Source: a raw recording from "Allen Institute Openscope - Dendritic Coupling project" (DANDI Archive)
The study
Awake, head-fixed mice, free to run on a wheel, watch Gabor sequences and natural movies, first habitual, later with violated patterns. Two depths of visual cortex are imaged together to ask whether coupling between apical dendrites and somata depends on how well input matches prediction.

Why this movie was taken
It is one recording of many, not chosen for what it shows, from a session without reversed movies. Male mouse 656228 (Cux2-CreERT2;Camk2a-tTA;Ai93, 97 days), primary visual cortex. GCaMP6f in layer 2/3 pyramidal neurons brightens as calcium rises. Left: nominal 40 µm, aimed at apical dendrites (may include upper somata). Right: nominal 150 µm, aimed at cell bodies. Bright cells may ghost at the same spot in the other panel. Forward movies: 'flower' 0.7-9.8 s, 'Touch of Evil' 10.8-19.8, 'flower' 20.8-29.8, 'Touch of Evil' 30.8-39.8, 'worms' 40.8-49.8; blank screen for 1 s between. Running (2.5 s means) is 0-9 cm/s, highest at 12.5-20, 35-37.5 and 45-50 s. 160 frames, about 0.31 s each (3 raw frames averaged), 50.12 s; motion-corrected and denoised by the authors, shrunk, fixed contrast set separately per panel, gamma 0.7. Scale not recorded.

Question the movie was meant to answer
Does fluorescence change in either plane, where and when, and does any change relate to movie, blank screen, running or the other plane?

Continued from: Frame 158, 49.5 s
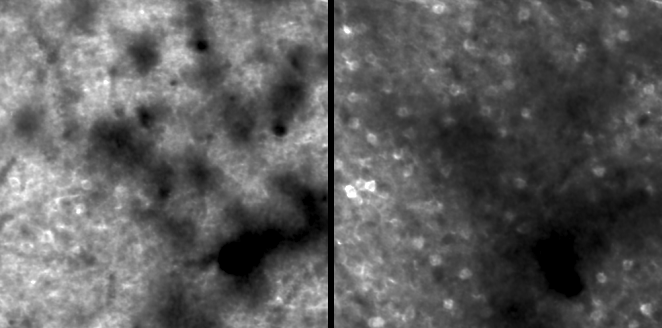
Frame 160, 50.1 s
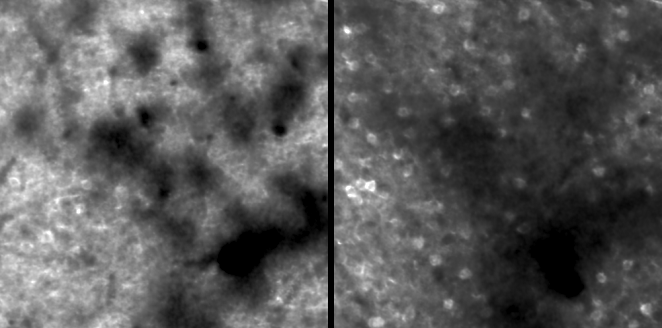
Two deep-plane neurons finish their bursts as "worms" gives way to the blank. The left-edge cluster cell continues clearing calcium, from filled at 49.5 s to a ring by 50.1 s, while its brightest neighbour stays steady. The edge-cut soma near the upper left corner peaks around 49.8 s and is slightly weaker by 50.1 s, too late in the recording to tell whether it would stay active through the blank. Diffuse signal, a few per cent up at 49.2–49.8 s, is back to baseline by 50.1 s.

Overall, the strong fluorescence changes were brief, sparse and cell-specific in both planes, over a weak diffuse signal that rose across the whole field in both planes near 14, 17, 37 and 49 s, mostly during faster running. Three deep neurons each fired at a nearly constant delay after onset in three of five presentations: the upper-left cell at 3.4–3.6 s, the right-edge cell at 6.4–6.6 s and the edge-cut cell at 8.4–8.8 s. For each, the presentations included different movies, which fits timing within the trial at least as well as film content. Blanks brought no consistent response, and no shallow signal could be securely assigned to a deep soma's apical dendrite.

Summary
Layer 2/3 pyramidal neurons of mouse visual cortex combine visual and feedback input; spikes and dendritic depolarisation admit calcium, which GCaMP6f reports. Here most cells stayed near baseline while a few deep somata fired in brief, staggered events, usually fading within one to two seconds as calcium cleared. Three deep somata brightened together at 1.3 s in "flower", one of them, at the upper right, saturating. The neuron near the upper left edge burst at 14.2 and 17.0 s in "Touch of Evil", at 24.3 s in "flower" and at 34.4 s in the "Touch of Evil" repeat. One right-edge soma fired at 17.3, 27.4 and 37.2 s, and one edge-cut soma from 19.2, 29.6 and 49.2 s. During "worms", an upper-middle soma fired around 44.8 s and 45.7–46.0 s. A left-edge cluster cell fired at 3.2 and 49.2 s, while its brightest neighbour stayed steady. In the shallow plane, an upper soma flared at 11.7–12.3 s, and thin processes, probably dendrites or axons, brightened at 12.0, 13.2, 18.3–18.6 and 36 s. Under these events, diffuse signal rose weakly across both planes, most near 14.5 s.

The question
The movie answers this partly. Fluorescence clearly changes in both planes, strongly in single deep somata and occasionally in thin shallow processes, weakly everywhere else. The best movie-related evidence is the upper-left cell's burst 3.4–3.6 s into both "Touch of Evil" showings and the right-edge cell's 6.4–6.5 s into both. However, each also fired at the same delay in the second "flower" and not the first, so elapsed time or chance is not excluded. Blanks brought no consistent change; the edge-cut cell's rises began before the screen went blank. Running is loosely related: diffuse signal was raised by about 4–10% of displayed brightness in both planes at 14.2–14.8, 16–18 and 36.6–37.8 s, during the fastest running, but it was slightly low at 46.5–48.5 s in another running bin. Axial movement could contribute. Plane-to-plane coupling of single cells is unresolved: some matches are probably ghosts, and no process was traced to a soma. Expectation was not tested.

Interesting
First, three deep neurons each kept a nearly constant delay after onset across different movies: upper left (14.2, 24.3, 34.4 s), right edge (17.3, 27.4, 37.2 s) and edge-cut (19.2, 29.6, 49.2 s). They could encode time within a trial, share a feature common to the films, or follow a slow rhythm near the 10 s trial length. Confidence that the delays repeat is high, in their cause low: each was silent in two presentations. Varying movie length and blank duration over many repeats would separate these.

Second, diffuse signal rose in both planes during the fastest running (14.2–14.8, 16–18, 36.6–37.8 s). Locomotion raises excitatory responses during visual stimulation [PMC5030095], but axial shifts during running also change fluorescence [PMC7318612]. Confidence is high that the rise is field-wide, moderate that it is neural. A calcium-insensitive reference label and frame-by-frame speed and pupil traces would test it.

Third, a shallow pinpoint beside the central-left dark patch brightened near the upper-left neuron's bursts (14.5, 24.6, 34.7 s), but not at 17.0–17.3 s, and it brightened without that cell at 41.9 s. It is therefore probably a neurite of another cell sharing some input, with low confidence. Event-triggered averaging across the session and a structural stack tracing the process would test it.

